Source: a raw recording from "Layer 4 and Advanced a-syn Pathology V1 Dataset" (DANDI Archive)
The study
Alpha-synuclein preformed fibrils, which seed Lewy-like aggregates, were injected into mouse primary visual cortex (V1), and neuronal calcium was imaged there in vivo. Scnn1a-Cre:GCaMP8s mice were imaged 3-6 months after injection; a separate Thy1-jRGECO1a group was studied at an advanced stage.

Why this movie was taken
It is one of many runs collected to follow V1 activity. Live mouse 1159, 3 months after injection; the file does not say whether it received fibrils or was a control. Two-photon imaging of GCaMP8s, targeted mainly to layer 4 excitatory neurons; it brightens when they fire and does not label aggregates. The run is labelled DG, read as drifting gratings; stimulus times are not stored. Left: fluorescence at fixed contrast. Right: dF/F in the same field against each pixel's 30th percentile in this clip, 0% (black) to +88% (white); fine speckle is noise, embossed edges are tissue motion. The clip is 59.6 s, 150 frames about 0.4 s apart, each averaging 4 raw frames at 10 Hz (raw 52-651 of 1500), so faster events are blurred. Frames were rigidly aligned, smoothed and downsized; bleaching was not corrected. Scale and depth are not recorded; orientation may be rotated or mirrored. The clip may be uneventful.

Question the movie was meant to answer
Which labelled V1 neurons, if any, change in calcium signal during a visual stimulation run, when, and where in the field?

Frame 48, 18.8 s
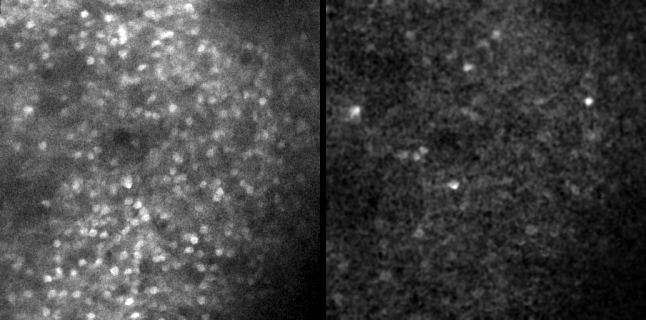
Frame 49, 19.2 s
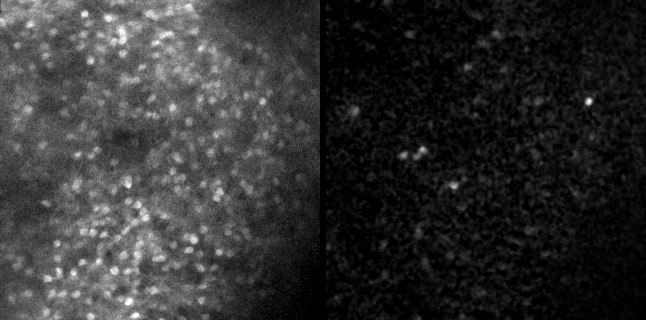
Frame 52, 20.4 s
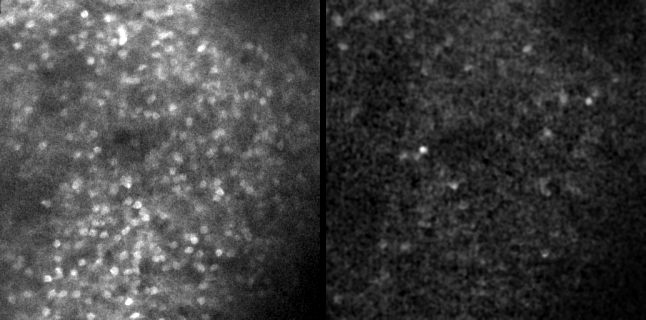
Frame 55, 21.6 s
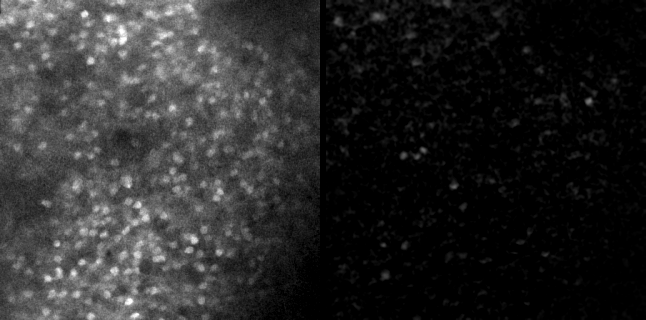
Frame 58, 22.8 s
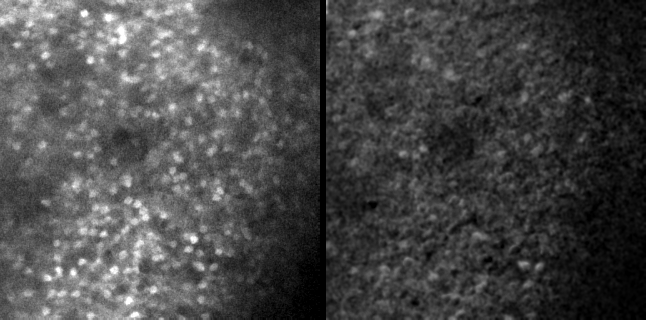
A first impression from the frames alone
The trio stays linked for about 8 s while its strongest member changes. The frames show the middle member alone at 16.8 s, all three at 18.8-19.2 s, the member nearest the patch strongest at 20.4 s, and the far member strongest at 25.2 s, when the 'pair near the dark patch' sits at the positions of the far and nearest members. The notes do not link that 25.2 s pair to the trio. The soma below the patch is faint at 16.8 s, strong at 18.8 s, still visible at 22.0 s and weakly visible again at 25.2 s. Repeated joint elevation with a changing leader suggests shared input with different timing or tuning phase rather than optical bleed-through from one cell, which would keep the ratios fixed. Sequential activation among local neighbours is a more speculative reading.

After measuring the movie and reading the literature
Three neighbouring cells follow a wider shared rhythm
In one event, three neighbouring visual-cortex cells brighten together for about nine seconds while the brightest one changes, and cells far away in the same field rise and fall with them, so the trio looks like part of a wider active group, although a small extra local link is not ruled out.

Stimulus times, running, injection status and the 10 Hz data are missing, so the cause of this event cannot be tested. What can be tested is whether three neighbouring cells do anything that the rest of the field does not.

The observation holds, for one event in one movie. Beside the dark patch lie three separable cell bodies, with a fourth below. The middle cell is active alone from 16.4 s (dF/F 0.38, neighbours 0.10). All four are up at 18.8-19.2 s. The near cell dominates at 20.4-21.2 s (0.76 against 0.35-0.45). At 24.8-25.6 s the far cell leads the near one by only 0.06 +/- 0.04. Two of three leaders are solid. Ratios change several-fold in a three-source fit, so one leaking cell cannot explain it.

Shared input with individual timing is a fair reading, but it is not confined to the trio. I chose 23 of 312 cells more than 40 px away by their rise at 18.4-19.6 s, then asked what happens at 20.0-27.6 s. Their mean follows all four cells at r 0.77-0.91. Random sets of other distant cells average 0.33-0.55, and detrending leaves 0.60-0.87. The wider group is loose: 16 of 23 members exceed r 0.5 with the rest, and so do 56 of 289 unselected cells with the group mean.

A local remainder is not excluded. With the remote mean held constant, middle-near is at the 94th percentile for its distance in the held-out window but the 61st over the full clip; far-near is at the 71st and the 98th. No pair is in excess in both. The trio is more compact than chance at most thresholds (p 0.003-0.03) but not the loosest (0.15-0.19), and it was noticed before being tested. No similar trio appears in 0 of 4 other movies, and the same cells could not be sought because the fields differ.

Could processing have made it? Averaging to 0.4 s blurs order and can raise correlations; it cannot create separate cell bodies or the 2 s head start. The 60 s excerpt gives one event only. The per-pixel baseline shapes the right panel, so I measured the left one. Residual shift is at most 0.4 px, but it correlates -0.31 to -0.50 with the amplitudes, so a minor motion part stays possible. Slow focus change in a single plane cannot be measured.

Nearest known work is weak local clustering of tuning in mouse V1 (PMC4974656, PMC5078743) and stimulus-dependent shared variability (PMC3794294). I found no source paper. This is ordinary behaviour of a known kind.

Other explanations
1. Trio-specific local input or wiring, alone or on top of the wider drive (about 15%). For: raw r at the 97th-99th percentile for distance; compactness p 0.003-0.03 at most ensemble thresholds; residuals up to the 98th percentile in one window and 94th in the other. Against: no pair is in excess in both windows; compactness p 0.15-0.19 at the loosest threshold; trio picked after inspection; 0 of 4 other movies.
2. Ordered sequence among neighbours (about 3%). For: middle starts about 2 s early. Against: far and near first stay above threshold in the same frame; 1 event; last leader 1.3 s.e. in dF/F.
3. Optical bleed-through from one cell (about 2%). Against: three fitted sources and several-fold changes in ratio.
4. Movement or gain flicker (about 5%). For: vertical shift correlates -0.31 to -0.50 with the unmixed amplitudes. Against: shift under 0.4 px; gain-divided and brightness-partial results hold; the 23.2 s whole-field brightening does not produce a matching rise in the four. Slow axial motion is not measurable.
5. Fibril pathology: untestable, injection status absent.

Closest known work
Nearest: PMC4974656 (passages opened). In mouse V1, tuning similarity falls with distance, length constant 38 um. Same: neighbours tend to share responses. Differs: measured tuning in many cells; here tuning and scale are unknown and there is one event.
PMC5078743 (passages opened): weak clustering of orientation in minicolumns, hot spots in 3 of 14 layer 4 volumes. Differs: orientation maps, largely vertical.
PMC3794294 (passages opened): mouse V1 noise correlations higher for similarly tuned pairs and stimulus-dependent. Differs: layer 2/3, many trials.
PMC8643497 (passages opened): striatal fibril seeding raised whisking-linked pairwise correlation in layer 2/3 of S1. Differs: area, layer, 9 months, known groups.
PMC8376248 (abstract only): V1 ensembles in spontaneous and evoked activity. PMC11861588 (abstract only): layer 4 clusters of ipsilateral-eye cells.
Left as new: only the individual timing of these three cells in one event, not a new kind of behaviour.

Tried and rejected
- Bleed-through from one cell: rejected by three-source fit and changing ratios.
- Motion and gain flicker: judged unlikely, not fully excluded.
- Trio as a special local unit: not needed, since remote cells predict all four; a residual is left.
- Stimulus period from population onsets: weak autocorrelation peaks only (0.15-0.17 at 7.6 and 11.6 s), no usable timing.
- Matching the same cells in other runs of mouse 1159: fields differ.
- My first statement that middle-near is ordinary (61st percentile) holds for the full clip but not for the held-out window (94th), so it was narrowed.
- 10 Hz traces and the full 1500 frames are not available here.

